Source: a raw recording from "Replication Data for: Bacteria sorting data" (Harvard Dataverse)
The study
Group A Streptococcus is carried by flow through a deterministic lateral displacement (DLD) device, a microfluidic pillar array that sorts particles by effective size. The deposit holds the videos and images of bacteria in device 1 and in batch.

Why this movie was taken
It is one of several short clips of passages along pillar rows; others show outlets and an outlet reservoir. Flow runs left to right. The authors cropped it to about two pillar rows, in what is inferred to be the section with the first critical diameter. Large fixed circles are pillars; small moving objects are inferred to be bacteria or clusters. The species is non-motile, so movement is passive; whether the cells were alive is not recorded. Top: transmitted light (probably brightfield), no fluorescent marker. Bottom: the same frames, lightly smoothed, static background and pillar vibration subtracted; mid-grey is no change, dark and bright are optical contrast, faint pillar outlines are artefacts. All 222 frames are shown. 40X according to the file name; frame interval, duration, pixel size, strain and flow rate are unknown. No stimulus is recorded. The source is JPEG-compressed.

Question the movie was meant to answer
What path does a bacterium or cluster take relative to the pillar rows, and how is it oriented along the way?

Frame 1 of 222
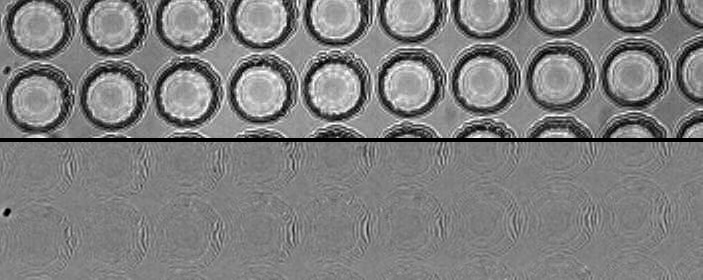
The system is Group A Streptococcus carried passively through a forest of pillars. These non-motile cocci, each about a micrometre across, divide along one axis and often stay joined by their shared wall, so a population typically holds single cells, pairs, chains and clumps. Chaining therefore sets both the size and the shape of the particle that the device sorts.

In DLD, the fluid passing each gap divides into streams. A particle whose effective radius keeps its centre outside the stream nearest the pillar is bumped along the tilted row, while a smaller one follows its stream and periodically slips through the row. For an elongated pair or chain, effective size depends on orientation: lying along the flow it can act nearly as narrow as one coccus, and tumbling against a pillar it can act larger.

Here the rows climb slightly downstream, and one compact dark object is entering the lane between them, just upstream of and above the first pillar of the lower row. It is slightly elongated and tilted across the flow, so it is probably a pair or small cluster, though individual cocci are not resolved. Bumping would keep it above the lower row; zigzagging would eventually carry it down between two of those pillars. One frame cannot tell which, nor whether the cells are alive.

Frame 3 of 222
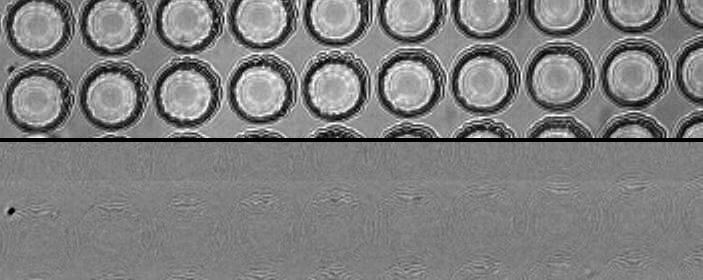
The flow is carrying the bacterial particle onto the upstream shoulder of the first lower pillar. It advances by only about a twentieth of the pillar spacing over two frame steps and rises very slightly, as expected for a passive body on a stream that must bend over the pillar to enter the gap. The small, similar steps show no sign of sticking or independent movement.

Its long axis still slants up and downstream, and seems to lean a little more toward the flow than at first. Fluid slows toward the pillar wall, so the end farther out should be pulled ahead, turning the pair or cluster this way. With so few pixels across it, the turn is only tentative. The particle stays compact, giving no hint that the cells are separating. It now runs close to the pillar's upper side, where its effective size will matter, but bumping and zigzagging remain equally possible.

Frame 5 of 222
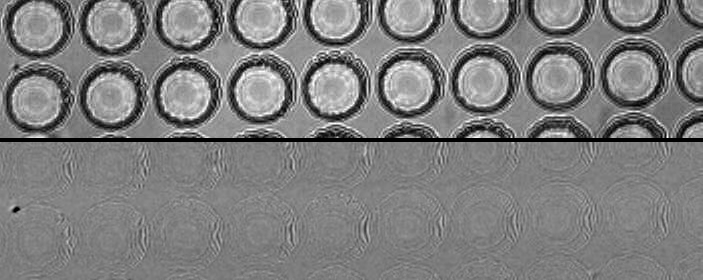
The bacterial pair or cluster is turning its long axis toward the flow as it is carried up the shoulder of the first lower pillar. The slant eases in each successive frame, from roughly diagonal to a shallow tilt that follows the local climb of the pillar surface. This strengthens the turn I called tentative. The sense fits shear near a wall, where faster fluid pulls the outer end ahead, and fluid stretching as it speeds into the narrowing gap would align the body the same way. The frames cannot separate the two.

The particle advances about 7% of a pillar spacing over the two steps, perhaps slightly faster than before, and rises only a little. It keeps moving beside the pillar and stays in one piece, so adhesion or break-up is not evident. Lying along the surface lets its centre pass closer to the wall, lowering its effective size just before the gap, but its route past the row is still undecided.

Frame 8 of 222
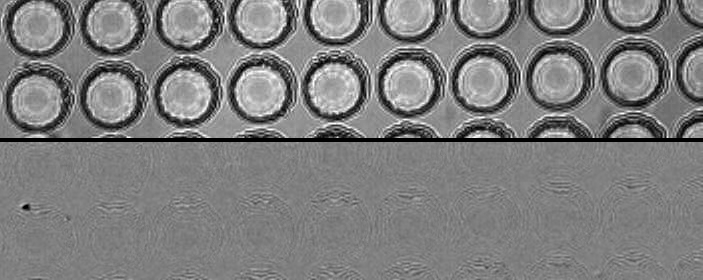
The flow is carrying the bacterial particle up toward the crown of the first lower pillar, and it speeds up as the gap narrows. It moves about 4% of a pillar spacing in each of the first two steps and about 5% in the last, still rising slightly. The same volume of fluid has to squeeze through less space there, so a passive body accelerates without any motility.

Its long axis is now close to the flow direction, so the earlier turn has nearly finished. In the last frame it looks like a wedge, blunt end downstream, but the pillar's edge pattern overlaps and splits its image here, so I would not read this as a change in cell arrangement.

A fainter body above this pillar's downstream shoulder also creeps downstream, at only about 1–2% of a spacing per frame. It keeps advancing while the pillar merely vibrates in place, so it is probably a second, smaller or out-of-focus bacterium, slowed where the channel widens behind the gap.

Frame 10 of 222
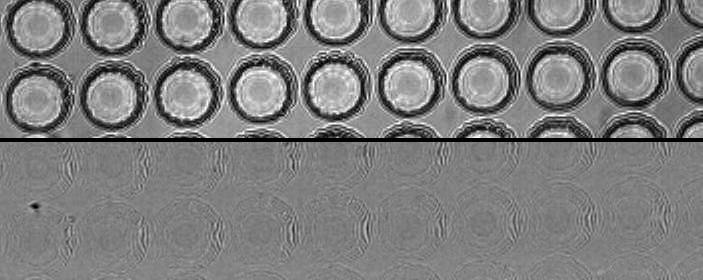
The flow now has the bacterial particle almost at the crown of the first lower pillar, close to the narrowest part of the gap. It covers about 6% of a pillar spacing in each step, so the earlier acceleration is levelling off, as expected where the channel stops narrowing. Its path is nearly flat, and its centre runs about midway between the lower pillar and the one above. The clear gap is only about a fifth of a spacing, roughly twice the body's apparent length, so either wall is near, but actual contact cannot be resolved.

The wedge shape does not persist: the image splits, then looks tapered and roughly aligned with the flow. That favours pillar-edge contrast, perhaps with some rolling, over rearranging cocci. Nothing separates or sticks.

The fainter body ahead creeps on in the wide space behind this pillar at about 2% of a spacing per frame. Slowing where the channel widens suits a passively carried bacterium, small or out of focus. Bumping or zigzagging is still undecided, and the path beyond the crown will tell.

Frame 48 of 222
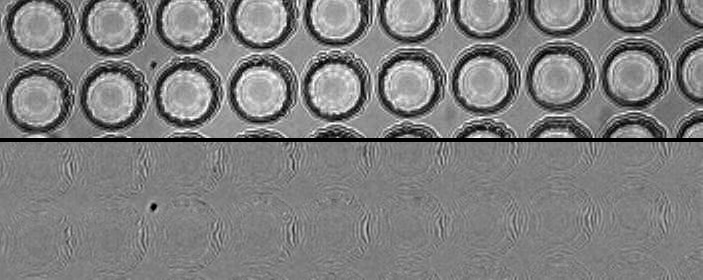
The flow has carried the bacterial particle about 1.6 pillar spacings, past the second lower pillar and toward the third. It stayed above the row, as a bumped particle would. That is weak evidence alone: the row climbs only about 1 in 24, so even a zigzagging particle would cross only about once in 24 pillars. More telling, it clears the second crown at least as high as the first, though one pillar's difference is too small to decide. Leaving the second pillar, it sinks about 6% of a spacing and then levels off. Its advance falls from about 7% of a spacing per frame at the crown to 3%, as expected where fluid spreads out between pillars.

The body also tumbles, once behind each of these pillars. Its downward, downstream slant turns upright, then becomes an upward, downstream slant, with the upper end swinging forward in the same sense as the first turn. Wall shear would do this, and compression along the decelerating flow probably helps hold it across the stream. The repeat suggests a turning cycle set by each pillar. Standing crosswise would raise its effective size most if it happened inside a gap.

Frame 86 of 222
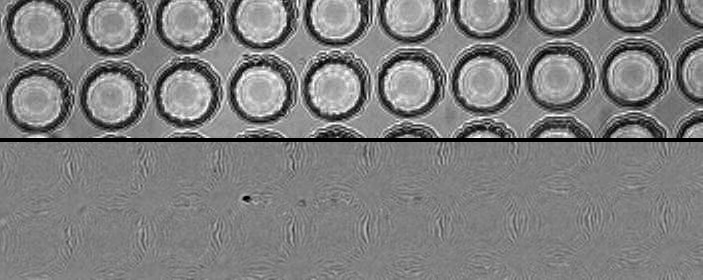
Flow has taken the bacterial particle over the third lower pillar and up to the fourth, about 1.25 pillar spacings, still above the row and still rising with it. It creeps at about 2% of a spacing per frame between pillars, then speeds up to 3–4%, as it did entering the first gap. Its long axis swings again from a diagonal slant to nearly along the flow. This repeat supports the turning cycle I proposed, driven by local shear and stretching rather than by the cells. Its steep pose behind the third pillar has not locked in, so effective size probably changes through each cycle; edge contrast hides its pose on the third crown itself.

The fainter body stays ahead in the same lane, now by about three-quarters of a spacing. It drifts past the fourth pillar, slowing as its gap widens while the dark particle accelerates. Both therefore follow the same fast-and-slow pattern of a passively carried body. Behind them, a still dimmer body has entered the lane and travels the same way more slowly, so this lane is carrying a loose procession of bacteria or clusters, not one alone.

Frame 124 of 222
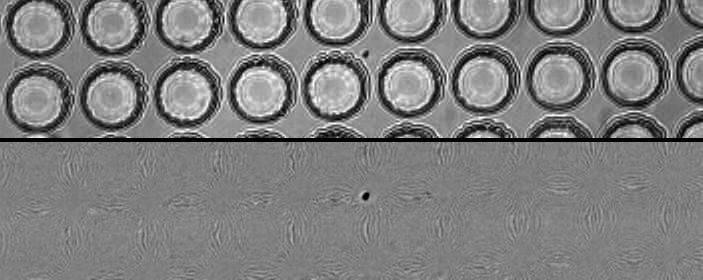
The flow has carried the bacterial particle past the fourth and fifth lower pillars, about 1.6 spacings, and it now slows from about 5% to 3% of a spacing per frame as the channel widens. The body repeats the tumble seen earlier: a downward, downstream slant turns upright, then leans upward and downstream. This strengthens the turning cycle set by local flow, with a crosswise pose between pillars; it stays in one piece.

The better sign of bumping is now building up. The particle has risen with the row, and it clears the fourth and fifth crowns at about half a pillar spacing above the pillar centres, as at the first two. A particle that simply kept its stream should by now be sitting slightly lower in each gap, though the expected drop is small.

The fainter body crosses the sixth pillar's crown, its lead nearly unchanged at about 0.8 of a spacing, so both are travelling at nearly the same average speed. Far behind, another out-of-focus body has entered the lane and also stays above the row. It moves more slowly, perhaps because it lies nearer the channel floor or ceiling, where flow is slower.

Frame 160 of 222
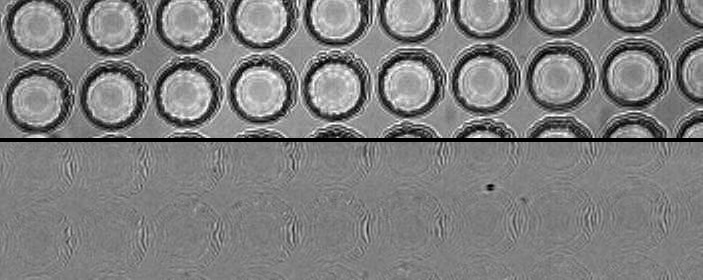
The flow has carried the bacterial particle past the sixth lower pillar and onto the crown of the seventh, about 1.7 pillar spacings. It keeps rising with the climbing row and again clears both crowns at about half a spacing above the pillar centres. This continues the better sign of bumping, but is not proof at this shallow tilt.

The gap entry repeats: the particle creeps at 3–4% of a spacing per frame, then accelerates to about 7% and levels off. Its long axis swings from nearly upright, through a diagonal slant, to lying along the flow. Over the sixth crown it is clearly drawn out along the stream; on the seventh, edge contrast splits its image, but the slants just before and after fit the same pose. It thus passes these gaps in its slimmer pose and stands crosswise in the wider space, where width matters less for sorting. It stays in one piece.

The fainter body slows and sinks along the seventh pillar's downstream shoulder, so its lead shrinks to under half a spacing. Part of this is slowing behind a gap, but it is also losing ground: it needs about 25 frames per pillar and the dark particle now about 21–23. Sitting lower, it probably follows a stream nearer the pillars; crossing is unseen.

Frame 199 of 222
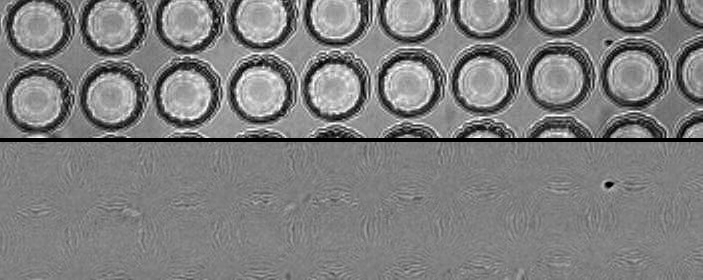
The flow has carried the bacterial particle over the eighth lower pillar and onto the upstream shoulder of the ninth, about 1.6 spacings, again rising with the row, so bumping is still favoured. But its turning cycle has slipped out of step. Behind the seventh pillar it keeps a downward, downstream slant through the wide space instead of standing up. It reaches upright only on the eighth pillar's upstream shoulder (frames 178–181), so it enters that gap crosswise. Near the crown it swings quickly to lie along the flow, then stays near that pose through the next wide space. Shear therefore turns it, but pillar spacing does not rigidly lock the turn. Entering broadside, it passed without sticking or visible break-up.

The fainter body loses ground, taking about 26–28 frames per pillar against about 23, and its lead falls to 0.2–0.3 of a spacing. It dips nearer the row between pillars, so a slower stream closer to the wall is likely. It too stays above the row.

Upstream, a longer, lobed, out-of-focus body has entered the lane, probably a chain about a quarter of a spacing long. It lies along the flow over the first two pillars and stands steeply between them, so it swings in a similar way.

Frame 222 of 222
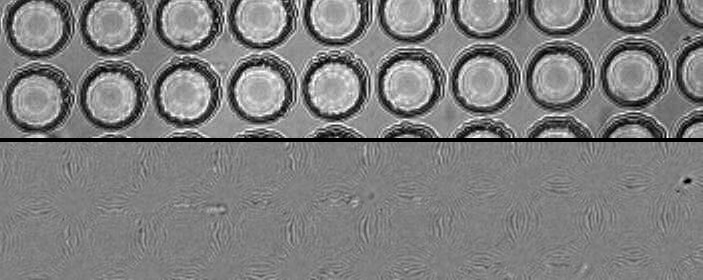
The flow has carried the bacterial particle over the ninth lower pillar to the upstream shoulder of the tenth, about 1.1 spacings, again rising with the row. It slows to about 3% of a spacing per frame in the wide space, then quickens slightly. It passes the ninth crown lying along the flow, stands upright behind it, and then swings up and downstream to a shallow slant. The usual phase has thus returned after the slip at the eighth pillar.

The dark particle also overtakes the fainter body, which lies nearer the row and in this wide space moves at roughly half its speed. That supports a slower stream closer to the pillars. The fainter body was already separate and ahead when the movie began, so it is neither linked to the dark one nor shed from it. It too rises toward the tenth pillar, so neither crosses the row.

The probable chain upstream turns upright behind the second pillar and lies along the flow over the third, but then remains along it in the wide space beyond. Crosswise standing between pillars is therefore common, not obligatory. Bumping with shear-driven tumbling fits the dark particle best. Nine pillars still cannot exclude a rare later crossing.

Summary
Group A Streptococcus is non-motile, so flow alone carries these bacteria. In a DLD array, a particle too wide for the stream nearest a pillar is bumped along the tilted row; a smaller one periodically slips through. One compact, slightly elongated body, probably a pair or small cluster, enters above the first lower pillar at frame 1. It reaches that pillar's crown by about frame 10, the second by 35, the seventh by 159, the ninth by 205 and the tenth's shoulder at frame 222. It averages about 4% of a pillar spacing per frame, 2–3% between pillars and 5–7% in gaps. It never crosses the row, rising about 0.4 spacing with the row's climb. Its axis turns in one sense, usually along the flow in gaps and crosswise between them, but the cycle slips at the eighth pillar. A fainter body, ahead from the start, is overtaken between frames 214 and 218. Dimmer bodies follow in the same lane, including a probable chain from about frame 163. Real times are unknown because the frame interval is unrecorded.

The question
The movie largely answers it for one body. Its path is bump-like: at all nine crowns its centre passes about half a spacing above the pillar centre (0.48–0.53), near mid-gap, with no drift toward the row. With a row climb of about 1 in 24, I estimate that a particle keeping its stream should have sunk by roughly 0.05 spacing, a few pixels, so the evidence is fair, not final. A rare crossing beyond the field remains possible. Orientation is usually along the flow in gaps (clearest at frames 136–140 and 204–206) and upright or diagonal between pillars (frames 19, 43, 97, 148, 212). The exception is the eighth gap, which it enters upright (frames 178–181) before lying along the flow through the following wide space (186–200). On several crowns, pillar-edge contrast hides the pose. One well-followed body cannot represent the population.

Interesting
First, the body makes about eight half-turns over nine pillars. Most come one per pillar, but one is missed, so local shear and stretching seem to drive the turn without pillar spacing rigidly locking it. By the usual formula, critical diameter is 1.4 × gap × (row slope)^0.48 [PMC8951003], which here is about 0.06 spacing for a gap near 0.2. The body looks about 0.08 by 0.11 spacing, so even its slim pose might be bumped, which could explain why the slip did not alter its path. Blur inflates its apparent size, so confidence is low. Higher magnification of single cells, pairs and chains would test this.

Second, the fainter body averages about 92% of the dark body's speed. It is faster in some gaps but slower between pillars, where it dips nearer the row, deeply and shallowly in alternate spaces. A stream closer to the pillars explains the dips. The alternation could mean a lopsided pair or chain making half a turn per pillar, with only one end visible. That is a guess; focal stacks or fluorescent staining could test it.

Third, neither the dark body nor the probable chain shows visible break-up or lasting adhesion. Their cell links may withstand this shear, though unresolved cocci make this moderate at best. Raising flow rate, with wall-labelled strains differing in chaining, would test it.

